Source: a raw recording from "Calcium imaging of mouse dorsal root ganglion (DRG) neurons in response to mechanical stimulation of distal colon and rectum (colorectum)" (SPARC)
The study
The authors keep mouse ganglia connected to the colorectum ex vivo, in Krebs solution at 32–34°C, and record sensory neurons during distension, mucosal shear and chemical stimuli, to characterise colorectal afferents and map them across ganglia.

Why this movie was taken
It is one of many routine recordings, not chosen for what it shows. It films a live T12 ganglion of a male mouse (9.4 weeks, saline group) in widefield. VGLUT2 sensory neurons express the calcium sensor GCaMP6f (brighter when calcium rises). The stimulus, read from the file name, is probably graded distension (15 to 60 mmHg); onset times are not recorded. Only a small share of a ganglion's neurons serve the colon. Top: fluorescence, reduced in size. Bottom: same field, aligned, each spot's rise over baseline relative to its surroundings (black none, white 5%), lightly smoothed; it hides field-wide changes, and focus shifts, movement or debris can light it up. Rings or crescents there during shifts are probably dust. The 176 frames are one in 8 of 1401, so brief events can be missed. No time stamps (complete recordings last about 30–35 s); scale not recorded.

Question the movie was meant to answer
Do any neurons in this ganglion change calcium during the probable distension, and if so where and when?

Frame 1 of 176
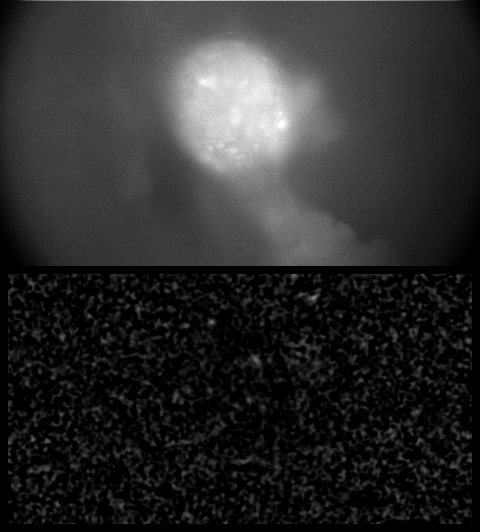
The T12 ganglion holds the cell bodies of sensory neurons whose axons run out to body wall and viscera and centrally to the spinal cord. Here it is the compact bright mass, with a dimmer strand, probably nerve or root, leaving it. A minority of these neurons end in the colorectum. When the gut wall stretches, mechanically gated channels in those endings should depolarise them, and spikes travel toward the cord. From other work, spikes that invade the soma open voltage-gated calcium channels, and GCaMP6f brightens within tens to hundreds of milliseconds, then fades more slowly as calcium is pumped out. The probable graded distension therefore asks which somata are recruited, and when.

At this point the ganglion looks quiet. A few somata, near one end, at the flank and clustered near the strand, outshine the diffuse glow of their neighbours, but a single frame cannot separate high resting calcium from stronger sensor expression, shallower position or autofluorescence. The rise-over-baseline map is almost all noise: the faint patches over the ganglion are no stronger than one lying outside it, so I would not call any of them a response. Whether stimulation has begun is unknown.

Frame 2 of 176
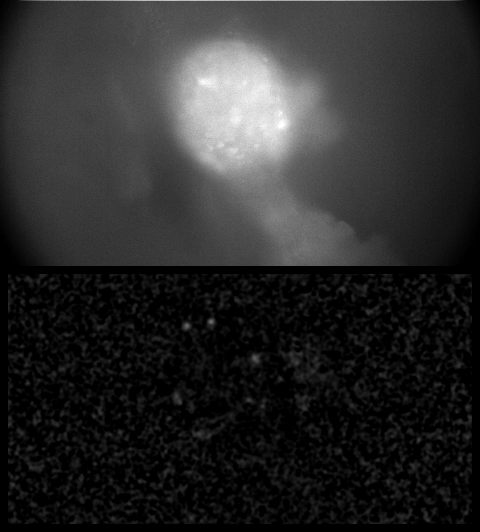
A few small sites in the ganglion hold slightly raised calcium, but none is seen to rise here. Two neighbouring spots near the upper margin each sit about 3% above their resting level, and a deeper one about 2%. I was therefore too quick to group them all with noise, since roughly soma-sized signals that stay put are better candidates for neurons. One of the margin pair was barely visible before and is now clearer, yet its fluorescence is the same in both frames; the background noise in the map has dropped, so no spikes need have arrived in the roughly 0.2 s between them.

The elevation is small. In other mouse ganglia studied this way a single spike usually adds more than 3% (PMC6513768), so low-rate firing could produce it, although blur from surrounding tissue would dilute the true change. The tissue has not shifted measurably, which makes movement a poor explanation for these compact spots. Spontaneous firing or a signal begun before the recording is as possible as distension. A single spike-driven transient should decay within a second or two.

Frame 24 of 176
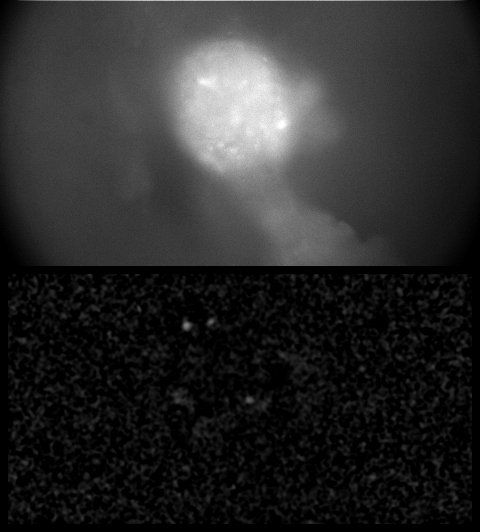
The two neurons at the upper margin are probably firing repeatedly, while a deeper site had only a brief calcium elevation. The deeper spot sank into the noise within about 1–1.5 s, as expected if pumps cleared calcium after a few spikes, though we have no clear onset. One margin site climbs from about 3% to nearly 5% over the first 2 s and then stays near 4%; its neighbour holds near 3%. GCaMP6f in such somata usually returns to baseline 1–2 s after a spike (PMC6513768), so holding for roughly 4 s weakens my idea of a few spikes there. The ganglion moves far too little to light up these sites, and they do not rise together.

Another roughly soma-sized spot, in the half of the ganglion nearer the strand, brightens intermittently, once about 2 s earlier and again now at about 2%. It is a candidate neuron firing in short bouts, but so small a signal does not establish a response. Diffuse patches over the flank and adjoining tissue only fluctuate, and no broad recruitment is visible. Nothing yet ties these changes to distension.

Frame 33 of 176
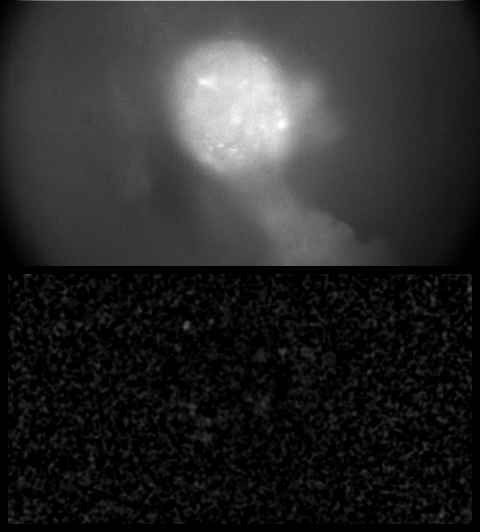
The candidate neuron in the half of the ganglion nearer the strand lets its calcium fall back toward baseline. Its signal held for about 0.4 s at roughly 2.4%, then halved within about a second. A small spike-driven load cleared by pumps and exchangers would decay at roughly this pace as GCaMP6f releases calcium. That supports a brief firing episode over lasting recruitment, and its earlier flickers at the same place suggest a cell that fires in short bouts.

The pair at the upper margin is also declining, more slowly: the stronger site falls from about 4% to 3% and its neighbour from about 3% to 2%. Waning activity explains this better than movement, because the ganglion has shifted by much less than a soma and such a shift would change these sites by only a few tenths of a percent. Elsewhere, faint patches only flicker. No sustained or spreading response has appeared, so nothing points to distension recruiting neurons here yet.

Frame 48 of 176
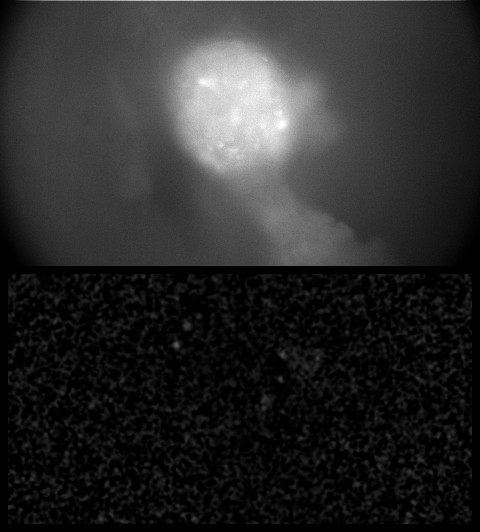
A neuron at the ganglion's margin, next to the persistent upper-margin one, gains calcium and keeps it. Its signal emerged within about a second, reached roughly 3% and stayed there for about 2 s, until now. Repeated spikes could hold a soma at such a plateau, with calcium entry balancing extrusion, whereas a single GCaMP6f transient would probably have decayed.

The older site nearby held near 3.5% through most of the interval and dimmed only near the end, so I called its decline too early. Its companion keeps falling, to about 1%. Another spot on the same side, nearer the strand, stays weak and flickers.

The margin sites follow different courses, one rising while another holds and a third fades, and the tissue has barely moved, so a shared shift of the rim cannot produce them. Cells firing on their own schedules is the better reading. The diffuse brightening of the adjoining tissue is out of focus and says nothing about single cells. No soma brightens visibly in the fluorescence view, as expected for changes of only a few percent, and recruitment by distension remains unproven.

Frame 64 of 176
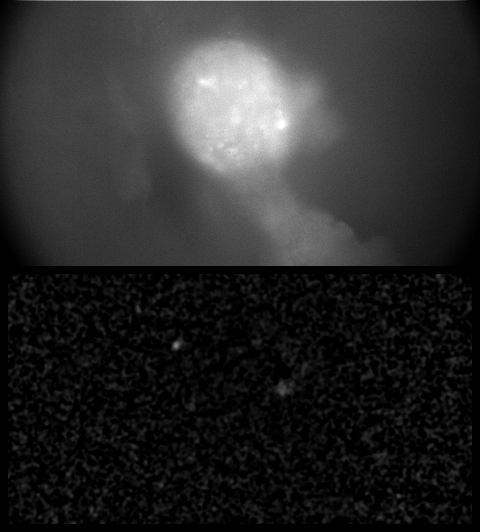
The brightest soma on the ganglion's flank may now be taking up calcium. A weak signal appeared at its position and grew over about a second, which fits GCaMP6f summing calcium from repeated spikes. The cell's centre is too bright to be measured in the fluorescence view, so the lack of visible brightening there says nothing, but its edges begin to gain, on opposite sides. Displacement would raise one edge and lower the other, and the ganglion has hardly moved, so the dark patch beside it is poor evidence against real activity.

The newer site at the opposite rim has fluctuated between about 2% and 3% for another 3 s and is now near its strongest, while its older neighbour fades to below 1%. Their divergence argues for separately firing cells. One soma in the cluster near the strand showed a faint blip early in the interval, under 2% and mostly gone within a second, as a few spikes might give. The diffuse signal in the adjoining tissue has faded. Several small cells active at once could mark early distension, but without an onset time this is a guess.

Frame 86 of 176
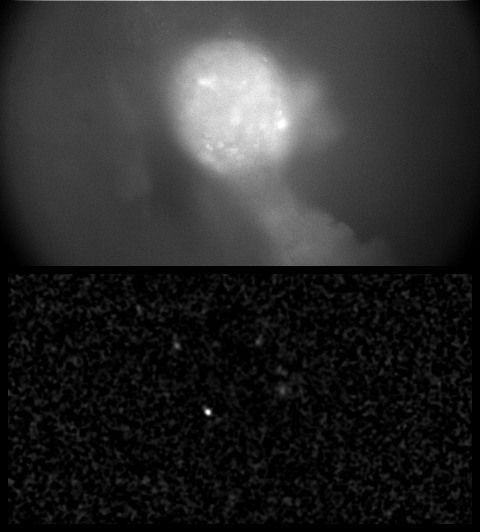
One neuron in the cluster near the strand is very probably firing repeatedly, the clearest candidate response so far. Its GCaMP6f signal emerged within the first second of this interval, climbed over about 2 s to roughly 8% and has stayed there for another 2 s. A single spike would probably already be decaying, so renewed calcium entry through voltage-gated channels probably keeps pace with extrusion. The cell was hardly visible at rest; it now stands out in the fluorescence view too, as a small new soma beside a dim one. It has no dark partner, and no shift of the tissue comes near explaining a change this large.

The neighbouring somata stay quiet and the older rim site weakens slightly. The flank soma's signal eases by about a third without vanishing, and a faint second signal begins above it, where the dark patch was. A separate cell beginning to gain calcium fits that better than a displacement relaxing.

Selective, sustained firing is what a slowly adapting colorectal stretch afferent might produce, but spontaneous activity remains possible without a known distension onset.

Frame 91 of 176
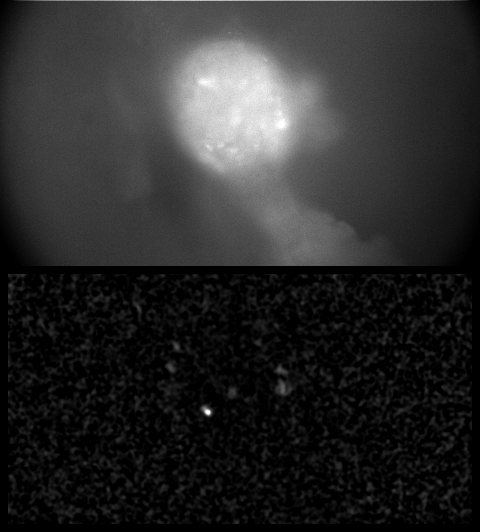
The neuron in the cluster near the strand keeps its calcium high, at about 8%, for another second, so it is probably still firing, with entry matching or exceeding extrusion. The signal now spreads to one side. The new part strengthens while the tissue stays still, so an adjoining soma starting to gain calcium is likelier than a displacement of the first.

Several other places rise modestly. The signal above the flank soma reaches about 2% and has two parts, while the signal over the brightest soma itself holds; two neighbouring sources would look split in this way. A broad spot, wider than a soma in focus, emerges at the rim below the older site and could be a cell lying out of the focal plane. A faint soma-sized signal deeper in the half nearer the strand lies close to a visible bright cell and could mark another neuron starting to fire, but it has lasted only about 0.2–0.4 s. Movement does not explain this scatter, because the ganglion has not shifted appreciably. Recruitment by rising distension remains a guess.

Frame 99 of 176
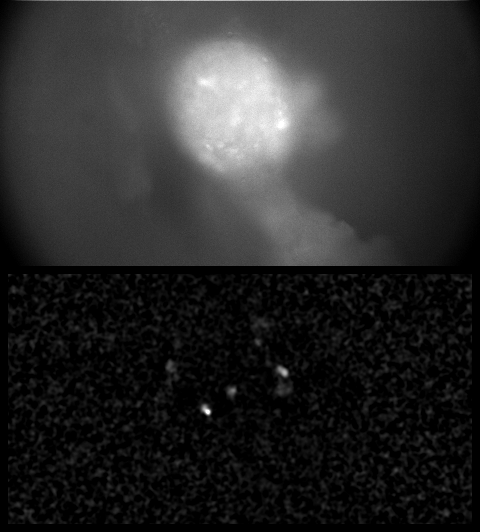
More neurons join the cell near the strand, whose calcium rises a little further to about 9%. The clearest is at the flank. The upper signal, some two soma widths from the brightest soma, climbs steadily from about 2% to over 4% in these 1.5 s, while the one over the brightest soma weakens. I attributed part of the flank signal to that bright soma, but a rise this large, with no matching loss beside it, is probably a separate cell. It is two-lobed, so two touching somata may contribute.

In the cluster, the part of the signal that spread to one side also grows, to over 4%, as a second soma touching the first would. The deeper candidate reaches about 3% over roughly 1.6 s, which fits calcium summing over a short run of spikes.

The elongated signals in cluster and flank do share a direction, but the cluster's somata are no less sharp than before and the ganglion has not moved, so smearing is not the reason. Staggered recruitment like this could reflect afferents with different stretch thresholds, though that is a guess without a pressure record.

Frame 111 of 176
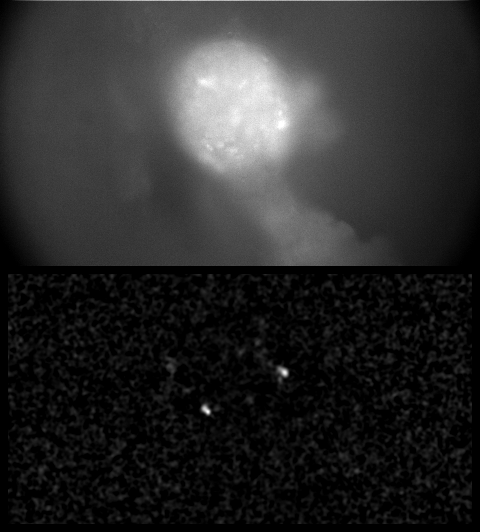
Three neurons probably keep their calcium high, while the deeper candidate has dropped out. The first cluster cell peaks near 10% early in this interval and then slips to below 8%, so its firing is probably slowing. The soma touching it goes the other way, from about 4% to between 5% and 6%, and the upper flank signal climbs from about 4% to 6%. Such opposite courses in adjoining cells mark them as separate sources. GCaMP6f would probably have faded after a single burst, so repeated firing is the likeliest explanation in each.

The deeper candidate dimmed and was lost within about a second, a pace at which pumps could clear calcium once spikes stop. The signal over the brightest flank soma faded in the same period. Neither loss needs a movement or focus change, because the tissue stays in place and equally sharp, and other cells keep rising through it. My suggestion of progressive recruitment of that deeper cell now looks premature: it fired briefly.

Sustained firing would suit slowly adapting stretch afferents, but whether pressure is being held is unknown.

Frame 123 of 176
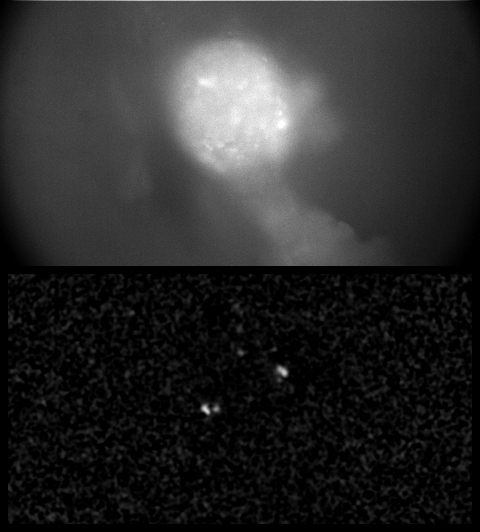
Another neuron in the cluster near the strand is starting to fire beside those already active. Its GCaMP6f signal was barely above noise at the start and climbs over these 2 s to about 4%, as calcium would if spikes arrived faster than extrusion could clear each load. A dark gap separates it from the first signal and it borders a neighbouring soma, so a separate cell fits better than spread from the first, and no movement of the tissue is large enough to mimic it.

The first neuron does the opposite: its calcium falls from nearly 8% to about 6%, so its firing is probably slowing, while the soma touching it holds at about 6%. The upper flank signal dims modestly, and a small compact spot above it begins to show. A deep site that had flickered in the opening seconds, nearer the strand than the recent deeper candidate, rises to nearly 3% for roughly a second and fades, which suits sporadic spikes.

Neighbouring somata need not serve the same target, and their changes do not run in step, so calling them colorectal stretch afferents remains a guess.

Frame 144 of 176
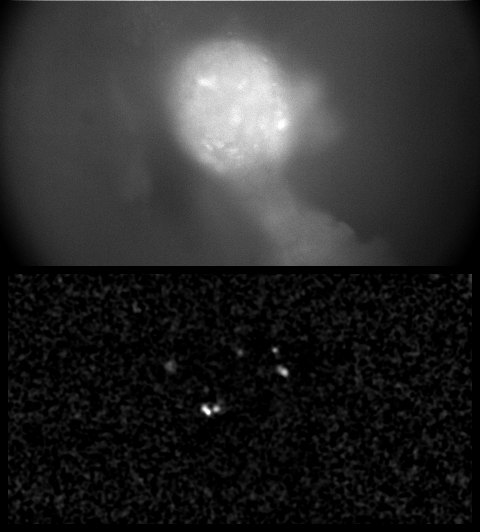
All three cluster neurons near the strand are probably still firing. The first one recovers: its calcium had dipped to about 6% and rises over these 4 s to about 10%, so firing has probably picked up again. The newest climbs to over 5% within about the first second and then holds near 6%, a plateau where entry balances extrusion. The soma touching the first changes little, so the two-lobed outline is two touching cells with separate calcium courses and not a displacement.

Another neuron joins at the flank, above the upper flank signal. Its compact spot, faint at the start, grows to about 4% over some 3 s, as modest sustained firing might do. It lies close to the rim, but no tissue shift is large enough to create it. The upper flank signal persists near 5%.

On the opposite margin, a broad patch returned in about the last 2 s at the place where one had shown earlier. Its width suggests a cell below the focal plane more than a sharply focused soma. Activity thus looks sparse and staggered, compatible with rising distension recruiting a few afferents, but that link remains a guess.

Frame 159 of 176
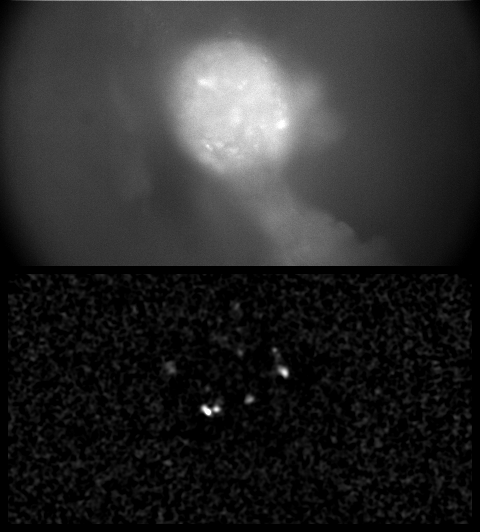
The first cluster neuron near the strand continues to accumulate calcium, from about 10% to about 13%, so its firing is probably still intensifying. The newest cluster cell edges up to nearly 7% and the soma touching the first stays near 7%, so entry probably keeps pace with extrusion in all three. Just above them a small soma-sized spot rises to about 3% and partly falls back, perhaps a short burst in another cell.

Another neuron, deeper in the half of the ganglion nearer the strand, has just become active. Its GCaMP6f signal was absent for most of the interval, then rose from faint to clear within about the last half second. It lies where the intermittent site flickered before, so the same cell is probably firing again.

The upper flank signal brightens from about 5% to over 6% during the first 2 s and holds, so my idea that its firing was slowing applied only to a passing dip. The smaller spot above it weakens slightly while a faint bridge forms between them, which out-of-focus cells could explain. The broad opposite-margin patch holds its weak level. The picture fits sparse, staggered recruitment by distension, but without a pressure record that remains a guess.

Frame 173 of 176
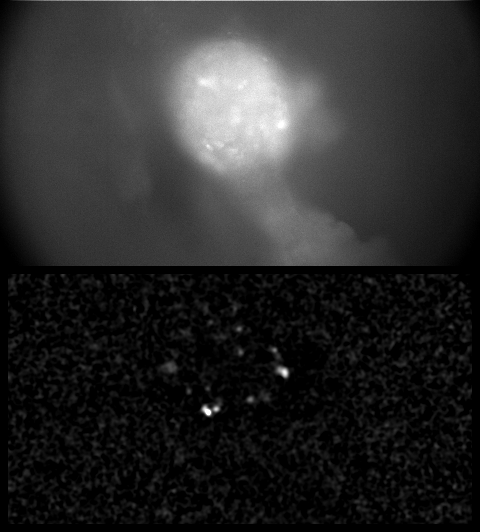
The deeper neuron in the half of the ganglion nearer the strand probably fires in bursts, not steadily. Its GCaMP6f signal fell from over 3% to about 1% within roughly 1.5 s, as calcium extrusion after a few spikes would allow, then returned within about half a second at the same place and to almost the same strength. That pattern makes it less likely to be a newly recruited, slowly adapting cell. A diffuse patch beside it on its return may be out-of-focus tissue.

The first cluster neuron stays at about 14%, its highest so far and no longer climbing, so calcium entry and extrusion have probably come into balance. The newest cluster cell eases from about 7% to 6%, and the soma touching the first also declines a little, so calcium entry may be slowing in those two. The upper flank signal rises slightly to about 7%.

Two weak compact spots in the upper half persist at nearly 3%, one of them for many seconds now, which would suit low-rate firing but is too small to call a response. With the recording nearly over, the strongest signals have not recovered, so no stimulus offset can be inferred, and distension remains an unproven cause.

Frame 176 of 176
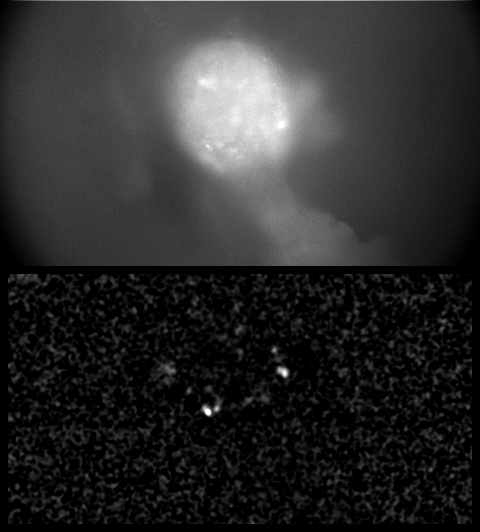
The first neuron in the cluster near the strand ends the recording with its calcium still about 13% above rest, so it is probably still firing. Over this last half second or so the upper flank signal holds above 6%. The newest cluster cell stays near 6% after its recent dip, and the soma touching the first ends slightly dimmer, as it would if firing slowed and extrusion began to win. The deeper neuron's signal weakens again, in keeping with its bursts. The weak upper spots keep their level, although the final map is noisier.

Overall, the best-supported answer is four neurons with lasting calcium rises: three neighbours in the cluster, beginning roughly 12–14 s, 15–17 s and 18–21 s in, and one or two touching cells at the flank from about 14–16 s. A smaller cell above the flank signal joined at about 20–22 s. Tissue movement is too small to produce these. Such sparse, staggered, lasting rises would suit stretch-sensitive colorectal afferents, but the cells shared no common step, and spontaneous firing fits as well. With no pressure record and no recovery seen, a link to distension is unproven.

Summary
Sensory neurons in this T12 ganglion send axons to body wall and viscera; tracing finds only a few scattered T12 neurons supplying the distal colon (PMC11263295). In a stretch-sensitive afferent, opened mechanically gated channels start spikes, and those reaching the soma admit calcium, which GCaMP6f reports. For roughly the first 12 s (frames 1–64) only weak signals of 2–5% appeared: two upper-margin cells already raised at the start that faded, and a third that rose at about 6–7 s. At about 12–14 s one soma in the cluster near the strand rose over about 2 s to 8%, dipped to 6% near 20–24 s and climbed to about 14% by the end. A soma touching it followed from about 15–17 s and a third cluster cell from about 18–21 s; each reached about 7%. An upper flank signal, perhaps two touching cells, rose from about 14–16 s to 7%, and a smaller cell above it from about 20–22 s to 4%. Two deeper cells fired briefly, one of them repeatedly. Most of the ganglion stayed quiet. Single GCaMP6f transients in such somata usually end within 1–2 s (PMC6513768), so lasting rises suggest repeated firing, although spikes were not recorded.

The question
Yes for calcium changes, no for their cause. Three cluster neurons (from about frames 68, 80 and 105) and the upper flank signal (from about frame 80) very probably raised calcium and kept it high to the end; the small flank cell (from about frame 112) probably did too. The margin spots and the deeper sites are weaker but probably also neurons: the ganglion moved too little to mimic them, and in another recording of this ganglion, also labelled as probable distension, several of the same places became active. There, however, the order differed: the first cluster cell led and the margin pair came much later, whereas here the margin pair came first. A different stimulus onset alone cannot reverse an order, so this argues against simple recruitment by rising pressure and for ongoing or independent activity. In the lumbosacral version of this experiment pressure rose in 5 s steps (PMC6513768), and no step shared by the cells is visible here. The movie does not show that distension caused any of the rises: stimulus type is inferred, onset and pressure are unrecorded, and the strongest signals do not recover.

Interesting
First, the cluster neurons became active about 3 and 7 s apart although two of them touch. They could have different stretch thresholds, or one could influence another through satellite glia, whose gap-junction coupling in mouse DRG increases after colonic inflammation (PMC4602093); this mouse had saline only. In the other recording the first cell fired strongly while both neighbours stayed silent, which speaks against obligatory coupling. I am fairly sure of the delays but not their cause; repeated distension with a pressure trace, then gap-junction blockers, would separate these.

Second, the first neuron's calcium stayed high for about 18–20 s but not steadily: it lost about a third and then rose to a new peak. That fits changing firing rate better than slow clearance after one burst. I am confident of the dip; soma electrophysiology and recording past stimulus release would test the reading.

Third, several of the same cells were active in two recordings in different orders. Ongoing firing is reportedly rare in healthy sensory neurons (PMC11017743), so dissection, or input from cut or mechanically loaded nerve, may drive it. Confidence is moderate; unstimulated recordings and lidocaine on the nerve would show which cells fire without distension.

